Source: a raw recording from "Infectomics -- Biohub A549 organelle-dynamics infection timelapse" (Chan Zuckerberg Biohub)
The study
Live A549 human lung adenocarcinoma cells carrying fluorescent reporters were filmed over time on Mantis, a combined label-free and light-sheet microscope, under three conditions: uninfected, dengue virus (MOI 5) and Zika virus (MOI 5), with 81 fields each. The collection was made to follow cell and organelle dynamics during infection.

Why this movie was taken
It is one of the 81 fields of the Zika well (B4), not chosen for what it shows, and may be uneventful. Left panel: fluorescence, green = CAAX-mScarlet (plasma membrane), magenta = H2B-IFP (nucleus). Right panel: label-free phase of the same field, one plane. No channel reports which cells are infected. 11 frames, 120 min apart, from 5 h to 25 h after infection (taking the archive's 'hours post perturbation' as the first frame); virus addition is not filmed. 0.260 µm per pixel. The fluorescence is a projection that may not span the cells' whole depth, shown with gamma 0.7 and fixed contrast; the brightest parts can saturate. Bleaching, drift and focus are not corrected. Fields of one well can overlap, so they are not independent replicates. With 2 h between frames, brief events can be missed and cells can be hard to follow.

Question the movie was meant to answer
Do the shape, membrane, nuclei, number or position of cells in a Zika-exposed well change between 5 and 25 h, and if so, how and when?

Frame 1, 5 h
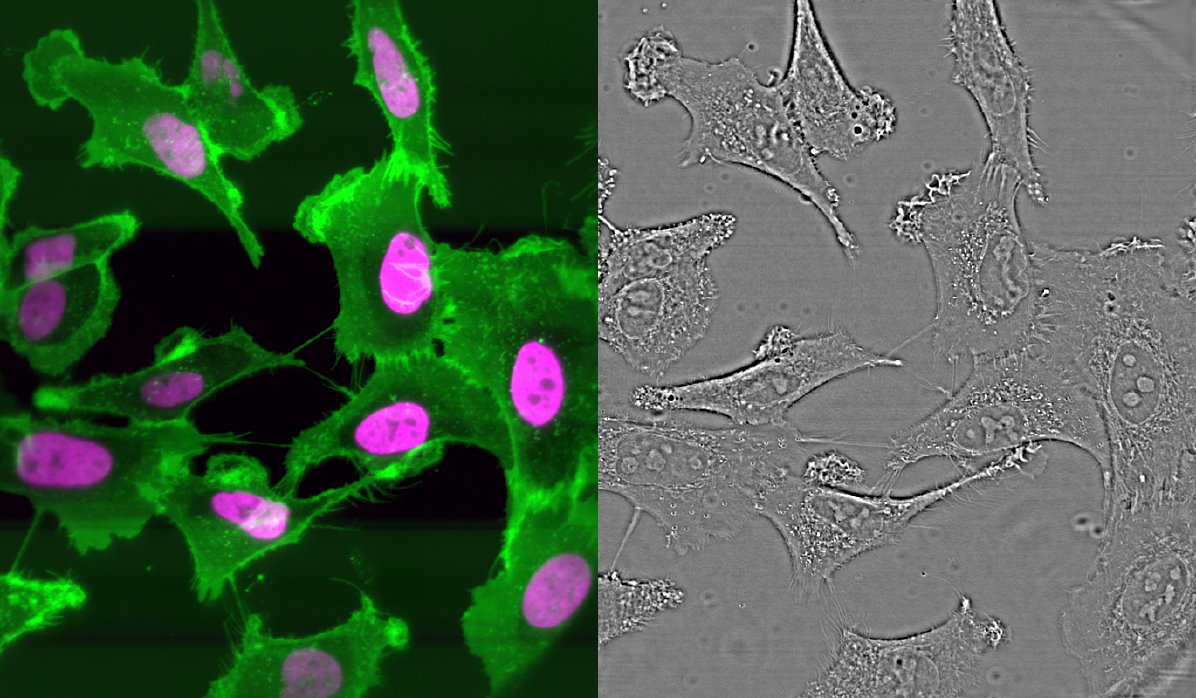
These A549 cells are lung adenocarcinoma cells that spread on the substrate, crawl by pushing out actin-driven protrusions, and divide when conditions allow. CAAX-mScarlet, anchored in the membrane by its lipid tail, outlines the cell surface, and H2B-IFP marks chromatin. In other work, Zika virus enters such cells by endocytosis and copies its RNA on remodelled ER near the nucleus, with overt damage usually appearing a day or more later. The movie asks whether that burden alters cell shape, nuclei, number or position. Nothing here identifies which cells are infected.

At 5 h the population looks alive, adherent and motile. About a dozen cells form a loose, subconfluent group. Several carry ruffled membrane at one end, rich in CAAX and textured in phase, opposite tapered tails, which suggests polarized migration. Neighbours interdigitate through fine spikes, and thin membrane tethers bridge the gaps. Most nuclei look interphase, with smooth outlines and nucleoli that exclude H2B; H2B brightness varies, probably through reporter expression. The exception is the upper cell, whose dim H2B forms a cluster of lobes and small bodies although the cell is spread and ruffling; a multilobed or micronucleated nucleus, as cancer cells often acquire after faulty mitosis, is the likeliest reading. In the central cell, CAAX-bright lines cross the nucleus, probably membrane folds in or over it. I see no rounding, blebbing or large-scale vacuolation, so this serves as an early baseline rather than an uninfected control.

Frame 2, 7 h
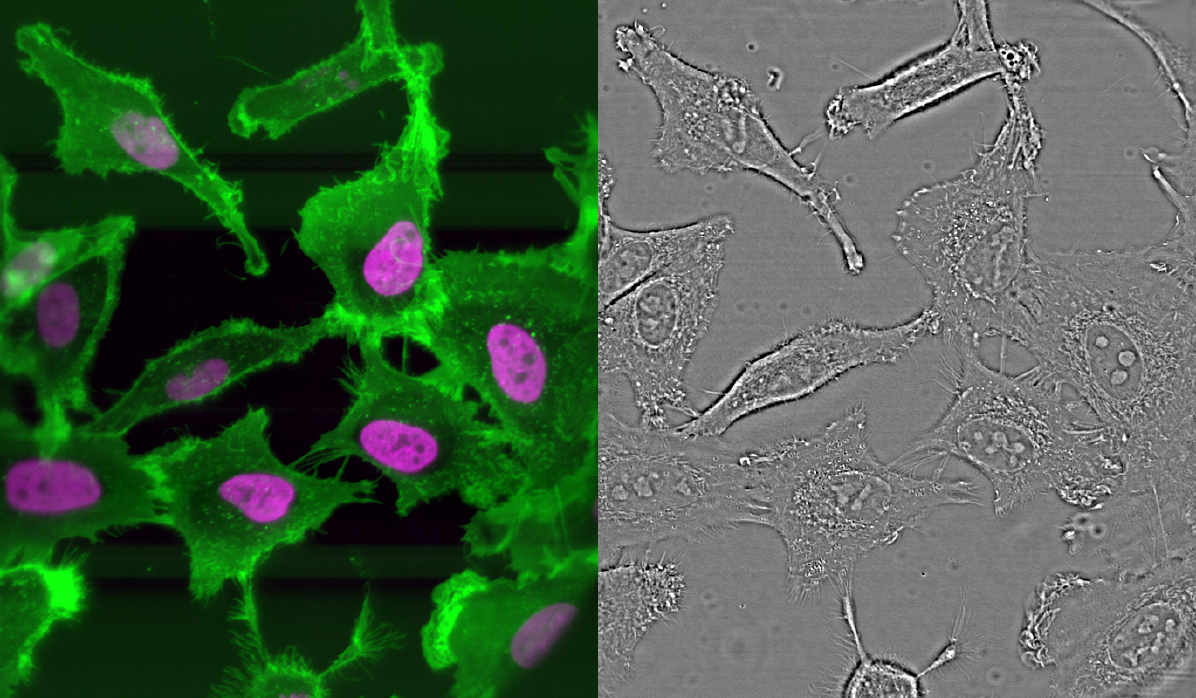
The cells are remodelling their edges and contacts over two hours, as motile A549 cells do, and I see no clear sign of infection damage. The cell above the central cell has withdrawn upward, its nucleus now out of view. The middle cell has partly pulled away from the central cell, opening gaps spanned by strands, while ruffling on its opposite side. Its lower-left neighbour has withdrawn a long arm and spread into a star shape, and the lower-right cell has raised a broad ruffle facing open space. Such changes probably reflect shifting actin protrusion, adhesion release and myosin contraction. The CAAX-bright patch over the lower-left neighbour's nucleus has gone, and the central cell's lines have faded, which favours transient membrane folds over nuclear damage.

The bottom cell has drawn in to a compact body with two branched arms; migration out of the field, contraction or early mitotic rounding could each explain this, since its nucleus is mostly cut off. The upper cell has narrowed and now shows only small, faint H2B bodies, either the same abnormal nucleus largely outside the projected depth or a more scattered one. The other visible nuclei remain interphase, and cells crossing the borders make local counts unreliable.

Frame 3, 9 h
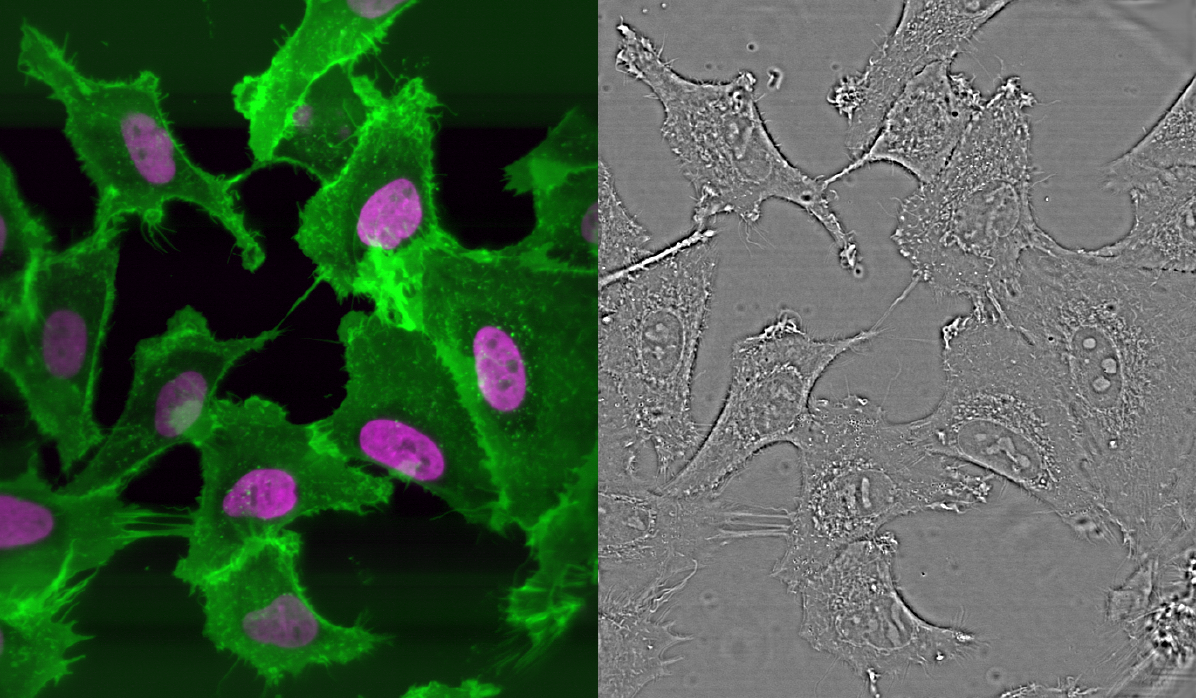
The cells keep crawling, spreading and rearranging their contacts, with no population-wide damage. A CAAX-bright cell is pushing in from the top, perhaps the one that withdrew there earlier, with its nucleus only partly in view. The central cell's nucleus has advanced about 12 µm toward it as the cell's narrow upward arm broadened into a ruffled body. The middle cell has spread into the gap behind, and pleated CAAX-rich membrane at their junction suggests overlapping or folded edges. The spindle-shaped cell has shortened and widened, raising a ruffle while its arm thinned to a tether, as expected if contraction outpaces adhesion release.

The bottom cell has flattened, with one interphase-looking nucleus now in view. Its compaction was therefore reversible; re-spreading after contraction is simplest, though an unseen division remains possible. The lower-right cell has contracted strongly: its nucleus has left view, a fan of fine CAAX-positive fibres marks its former footprint, and compact granular material lies at the edge. Crawling out, mitotic rounding or injury could each leave this picture.

The upper cell stays spread but still shows only small, faint H2B bodies, through weak expression, incomplete depth coverage or an abnormal nucleus.

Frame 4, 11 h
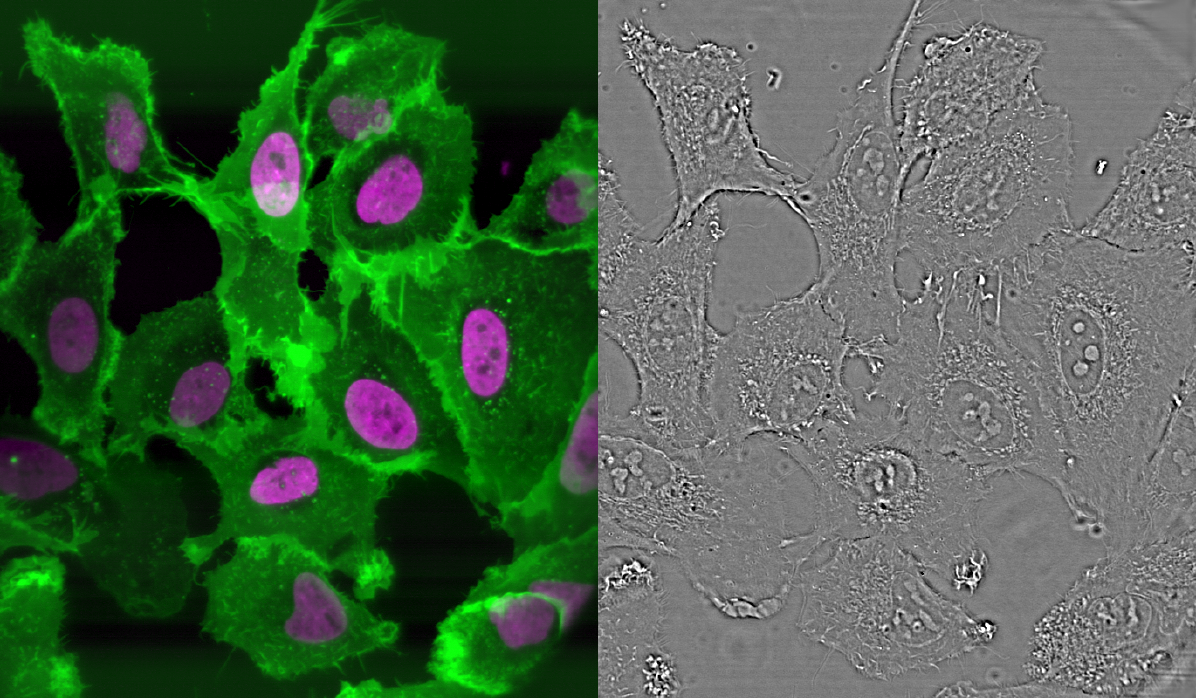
The cells are closing their gaps mainly by migration and spreading. The cell entering at the top at 9 h appears to have crawled deep into the group: its nucleus now lies beside the central cell's, a long tail trails behind, and its front fills former open space. CAAX-bright folds where that front meets its neighbours probably mark ruffling or overlap. The spindle-shaped cell has broadened. At lower left, a cell much dimmer in both CAAX and H2B now stands where a bright one was leaving the field, its nucleus holding less than half the earlier H2B brightness while its neighbours' held steady. It is therefore probably a different cell that has moved in behind a broad, thin lamella.

The faint upper H2B bodies are replaced by a dim, lobed nucleus with a small ring-like lobe. If this is the same cell, its nucleus is abnormally shaped but intact, rather than scattered. At lower right, spread cells with two overlapping nuclei now occupy the granular area, weakening the injury reading. A division of the contracted cell out of view would explain the pair, but so would a second cell moving in. One of these nuclei and the bottom cell's are indented. In other A549 work, Zika replication vesicles gather on one side of the nucleus as infection progresses (PMC13288479), which might press on it, but so can ordinary crawling. I see no mitosis or death.

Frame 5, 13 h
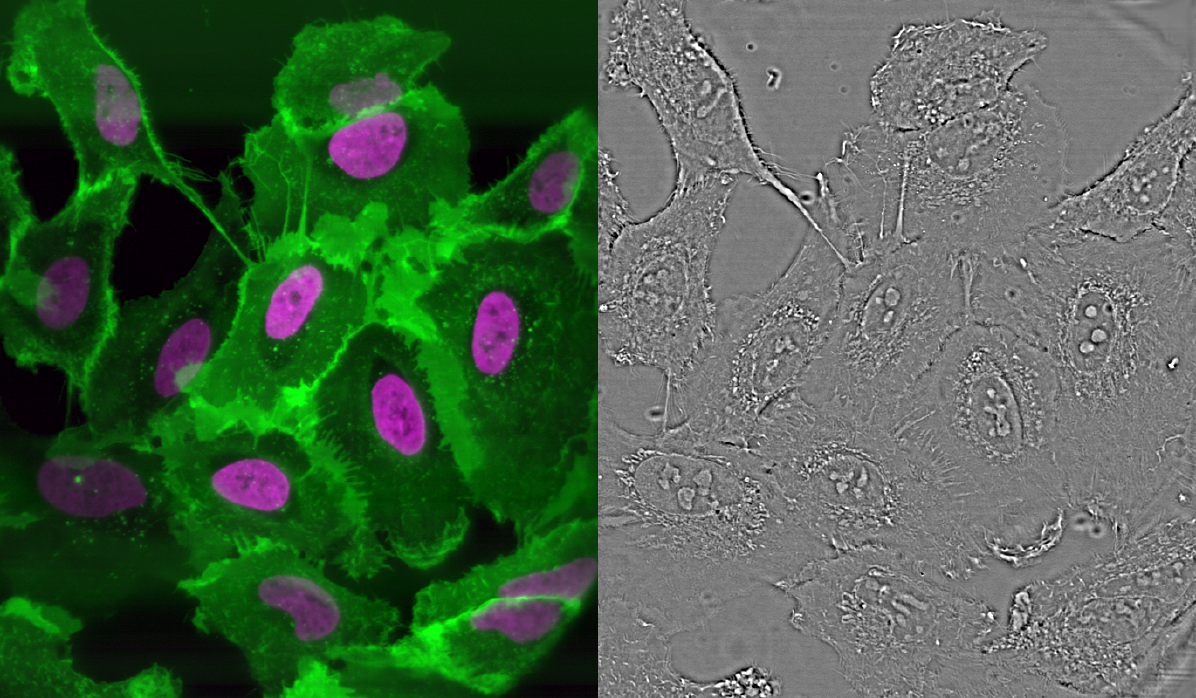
The group is packing together through migration and overlapping lamellae, with no visible damage. The cell that entered at the top has travelled deeper: its nucleus has moved about 33 µm and its long tail is gone. It now fills the central gap, and thin strands spanning to the cells behind are probably retraction fibres or adhesions still under tension. To its right, the large cell and the middle cell share a broad CAAX-bright band with a serrated edge, best read as one lamella lying over the other and doubling the membrane. The middle cell has also pushed into the space below, ending in a curved ruffle.

The lower-middle nucleus has lost its notch, consistent with reversible deformation during crawling. The faint upper nucleus, by contrast, keeps small lobes at one end, partly hidden by membrane overlap, so its abnormal shape is lasting rather than a passing dent. The bottom nucleus stays indented. At lower right, the two nuclei have elongated and still lie side by side in overlapping or adjacent cells; without visible mitosis, I cannot call them sisters.

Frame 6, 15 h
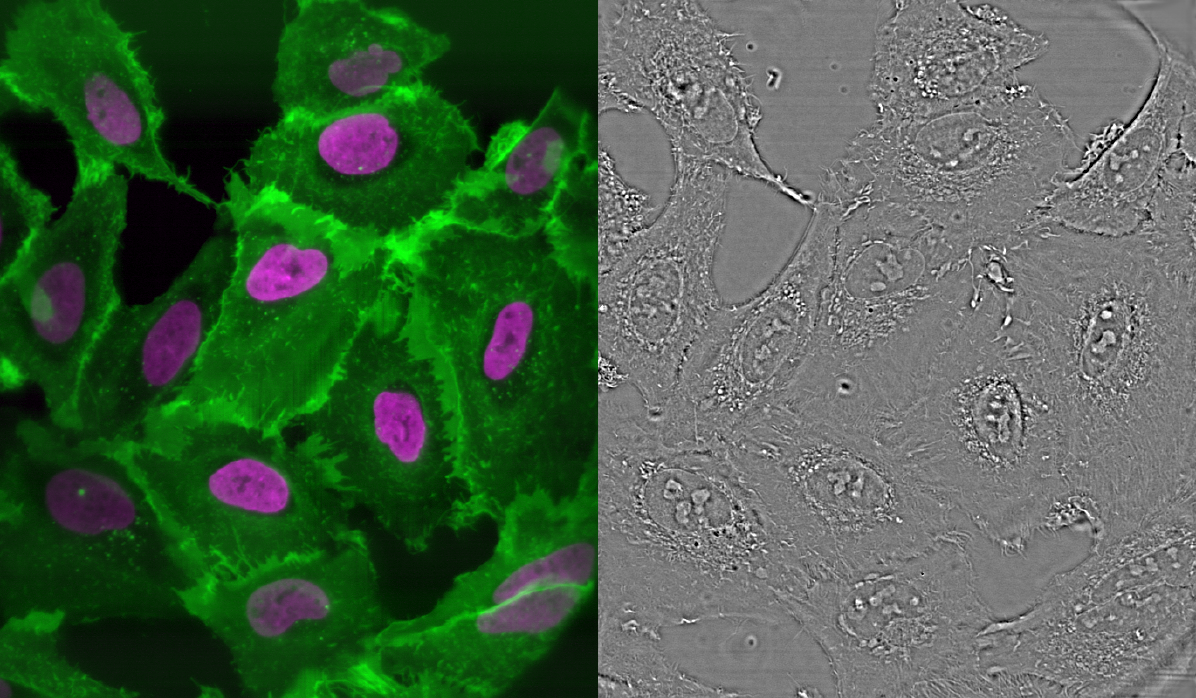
The cells are tightening the central group by spreading and releasing old attachments. The cell that entered from the top has turned its nucleus and shifted it slightly rearward, while a broad, thin lamella extends over the area ahead. Behind it, the tension strands are gone, and it now meets the central cell along a CAAX-rich, fringed seam, so they probably detached or were absorbed as the cells closed up. The upper-left cell's long arm has shortened and thickened, consistent with contraction after adhesion release. The CAAX-bright band between the large and middle cells has narrowed, as expected if their overlapping lamellae are sliding apart.

The entering cell's nucleus has gained a notch, the middle cell's has become shorter and lumpier, with granules crowded around it in phase, and the large cell's is slightly bent. Changing cytoskeletal forces could explain this; Zika-driven perinuclear remodelling is possible but untestable here. The bottom nucleus remains indented. I see no mitosis or death.

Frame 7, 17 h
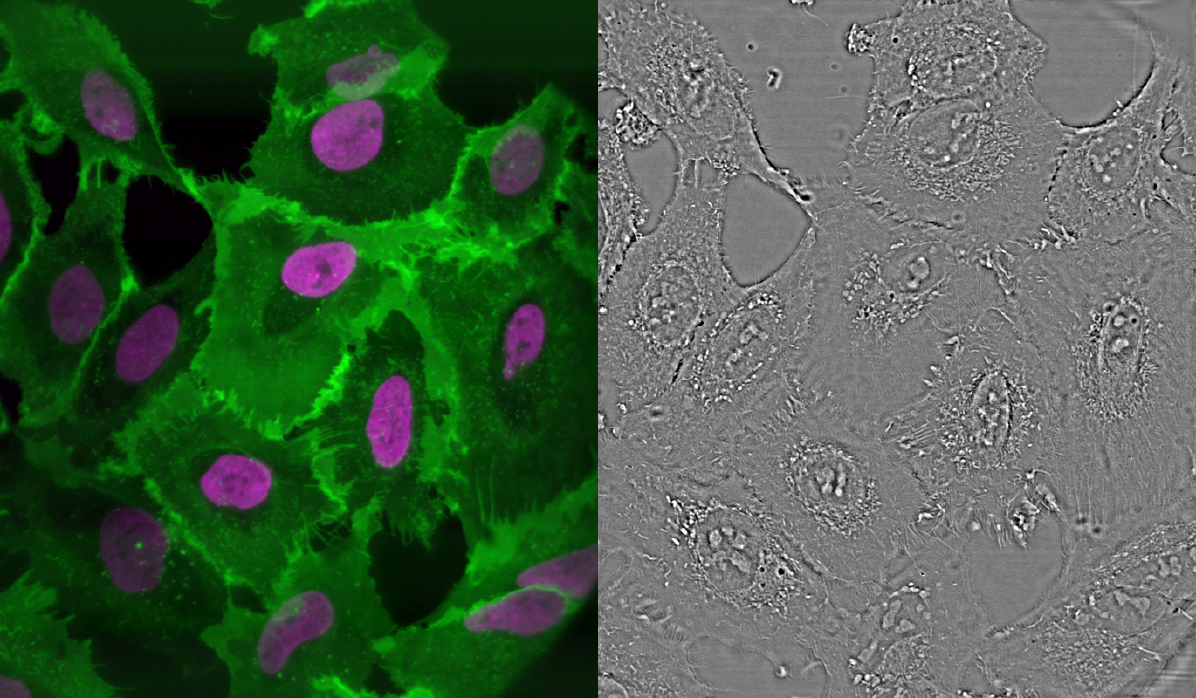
The group stays alive and adherent while its cells keep exchanging overlaps and reshaping their nuclei. The entering cell's nucleus has lost its notch and moved slightly toward the large cell, and the middle cell's nucleus has lengthened and smoothed. Both reversals favour passing mechanical deformation. In contrast, the large cell's nucleus now ends in a narrow, bud-like lobe; squeezing by the cytoskeleton, herniation or partial coverage could each explain it, and Zika involvement is untestable here.

The entering cell keeps its broad lamella, and a CAAX-dim pocket has appeared beside its nucleus, near clustered granules; probably organelles thicken the cell there and push membrane out of the projection. The CAAX-rich band between the large and middle cells has widened again, so my sliding-apart reading describes at most a temporary shift. Fine parallel strands between the middle and lower-middle cells suggest retraction fibres.

The faint upper nucleus keeps its lobes beneath a membrane overlap while its cell stays spread, so this is a stable abnormal shape and not a dying nucleus. I see no mitosis or death.

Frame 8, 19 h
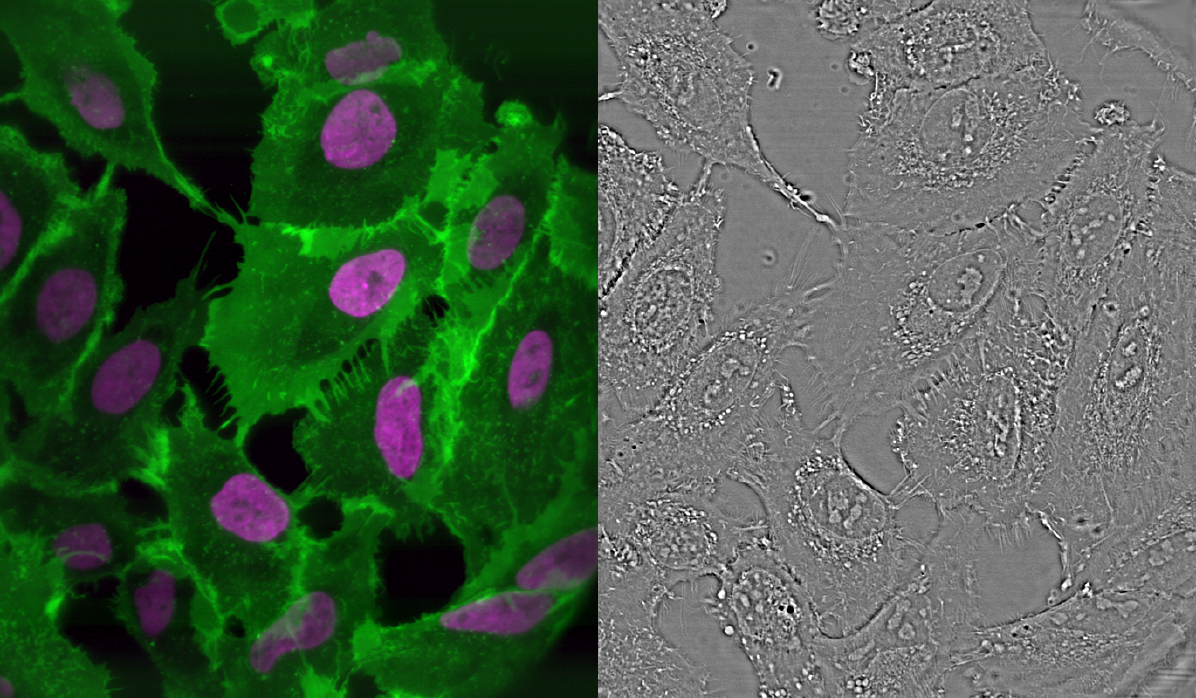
The central group is loosening, reversing its earlier packing. The entering cell's nucleus has advanced toward the right while its broad lamella pulls back from three neighbours, opening gaps lined with evenly spaced spikes. These are probably retraction fibres, drawn out where adhesions still hold as myosin contracts the edge. Coordinated motility could explain this without infection; early virus-driven loss of adhesion cannot be tested here.

At lower left, where one large, dim nucleus lay, two smaller, similarly dim nuclei now sit in separate, still-spread cells. Each has a little under half the earlier nucleus's area and about half its H2B signal, as expected when chromatin is shared between daughters. The corner cell's nucleus is still at the border, so it did not supply one of them. A division completed between frames is therefore the best reading, though the mitosis itself was not caught, and at least one cell could still cycle at this stage.

The large cell's nucleus is now a smooth oval, so its bud was probably passing deformation or partial coverage. The bottom nucleus stays indented. A small, granular, CAAX-bright body without visible H2B has appeared near the upper-right cell, perhaps a shed fragment or debris; no nucleated cell looks to be dying.

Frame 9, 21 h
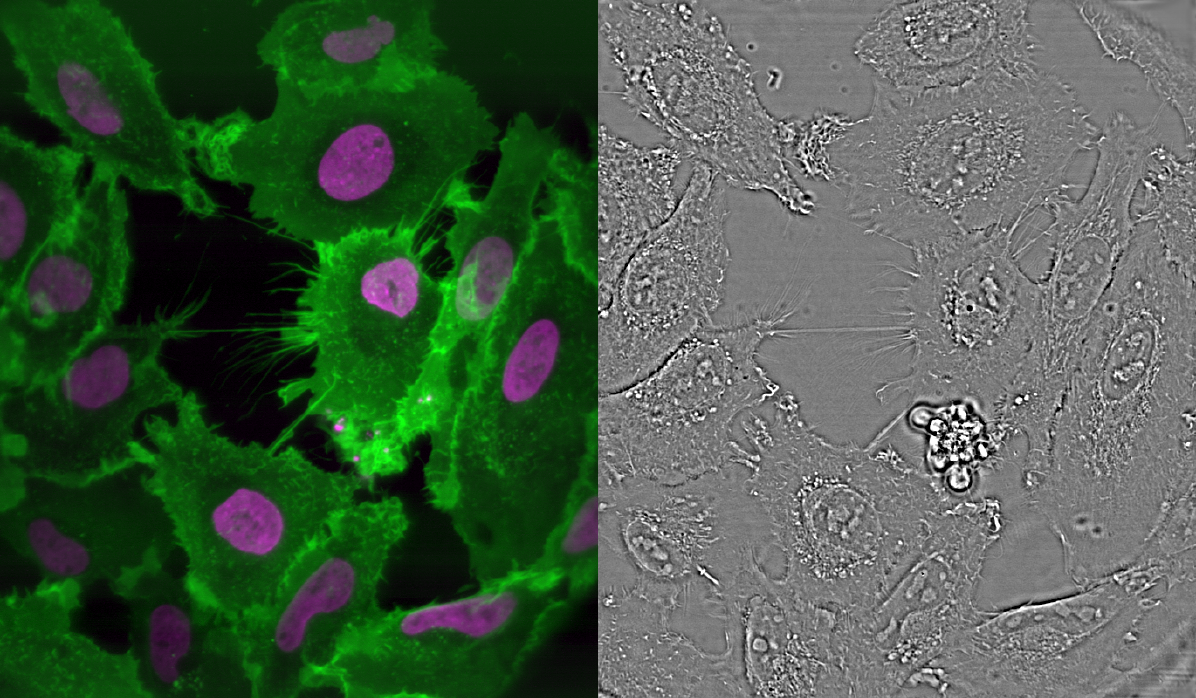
The middle cell has apparently died, the first clear death in this field. Its elongated, interphase-looking nucleus is gone; nearby lie small, bright H2B fragments among CAAX-rich membrane and a compact cluster of refractile blebs in phase. Condensed chromatin pieces with blebbing fit apoptosis, in which caspases dismantle the nucleus and myosin contraction drives blebs, completed or nearly so within two hours. Zika could be the trigger, but spontaneous death or light stress could also explain a single loss, and its lumpy nucleus at 15 h was no warning, having smoothed by 17 h.

The entering cell beside it has contracted strongly, leaving long retraction fibres across a large new gap, and its nucleus is smaller and angular. Its retreat had begun by 19 h, before visible fragmentation, so death alone does not explain it. The remains adjoin its membrane, but uptake is unproven. The other cells stay spread, and the upper-left cell has replaced its arm with a ruffled front. The two lower-left nuclei have moved farther apart.

